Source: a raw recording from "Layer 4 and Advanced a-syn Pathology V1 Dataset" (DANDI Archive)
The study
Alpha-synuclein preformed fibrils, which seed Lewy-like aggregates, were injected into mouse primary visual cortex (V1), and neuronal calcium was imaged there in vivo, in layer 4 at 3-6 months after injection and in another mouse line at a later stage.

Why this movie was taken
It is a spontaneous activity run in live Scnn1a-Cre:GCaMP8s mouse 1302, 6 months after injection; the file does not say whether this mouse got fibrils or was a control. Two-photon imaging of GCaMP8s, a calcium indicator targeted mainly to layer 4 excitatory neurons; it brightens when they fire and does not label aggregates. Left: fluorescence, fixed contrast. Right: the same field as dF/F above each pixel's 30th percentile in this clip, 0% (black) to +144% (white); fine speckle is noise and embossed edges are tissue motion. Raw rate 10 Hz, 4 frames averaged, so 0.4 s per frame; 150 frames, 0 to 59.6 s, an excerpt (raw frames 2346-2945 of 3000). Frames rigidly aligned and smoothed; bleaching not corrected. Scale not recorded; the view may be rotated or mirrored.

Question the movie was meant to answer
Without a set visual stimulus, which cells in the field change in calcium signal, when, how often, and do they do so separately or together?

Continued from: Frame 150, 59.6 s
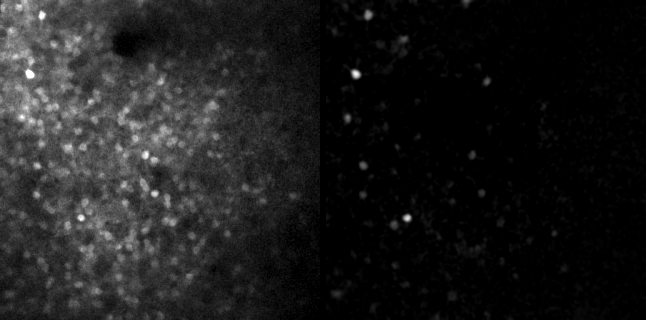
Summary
Layer 4 excitatory neurons of V1 receive thalamic and recurrent excitation. Their spikes admit calcium, which GCaMP8s reports as a brighter soma that fades as calcium is cleared. At 0.0 s about twenty somata were raised; by 2.4 s many were fading while others joined. At 6.4–6.8 s four well-separated cells fired nearly together as the tissue moved, and they stayed raised after it settled. A local cluster built up from 7.6 s, leaving two touching neurons bright from about 10.0 to 13.6 s. A central group followed from 10.8 s, expanded by 20.0 s with changing leaders, and waned by about 30 s. A scattered set then strengthened at 30.0–30.4 s and was mostly fading by 32.0 s. After the quietest stretch, around 35–36 s, activity restarted mostly cell by cell and passed between small sets until a fresh probable burst at 58.8–59.6 s. Seconds-long plateaus probably reflect repeated spiking, and overlap within groups may reflect shared or recurrent input.

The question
Largely answered for the visible cells. About 70 somata rose at least 45% above their surroundings; in the minute most did so in one visible bout, ten in two and six in three. Onsets were mostly separate: the most within 0.8 s was five, no more than expected when each cell's times are shuffled. Yet the number raised at once ranged from 3 to 22, a larger swing than independently shifted traces gave (P from 0.001 to 0.05 depending on threshold), so cells share a slow rise and fall. Two other spontaneous recordings, one from this mouse and one from another, show the same; neither is a known control. Near neighbours, within a fifth of the field width, were only weakly correlated (about 0.08, against 0.01 farther apart), which shared neuropil could explain. Compare 0.0, 20.0, 35.6 and 59.6 s. The 6.4 s event coincides with motion; the 30.0 s event has no sideways shift. Fine tissue texture also drifts slowly, so focus drift may add to the slow change. Saturation, background shifts and the clip-based baseline hide weak or constant activity, and dim tissue cannot be called silent. Nothing here addresses alpha-synuclein.

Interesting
1. Some neurons stay bright for seconds: the touching pair from 10.0 to 13.6 s, another soma from 33.6 to 39.6 s. After a peak, cells typically took about 3 s to lose half their signal, slow for this indicator. This could mean tapering, sustained spiking or slow calcium clearance. Moderately confident of spiking in the plateaus; test with simultaneous cell-attached recording and unsaturated traces.

2. Close neighbours swap activity, as in the pair below the central soma at 26.8–28.0 s, and a soma-sized spot stays dark within the active group at 20.0 s. Selective input or local inhibition could produce this, or chance. Fairly confident of the offsets, not of the cause; test with neuropil-corrected cross-correlations over the full recording, then by silencing interneurons.

3. Scattered neurons brighten nearly together at 6.4–6.8 s, as the field jumps by about 1% of its width, and at 30.0–30.4 s without such a jump; and the number of active cells drifts over tens of seconds. Movement or arousal might recruit them, or focus change might mimic this. Low confidence in a behavioural link, though persistence supports real calcium changes in some cells; test with running and pupil records plus a calcium-independent reference fluorophore.

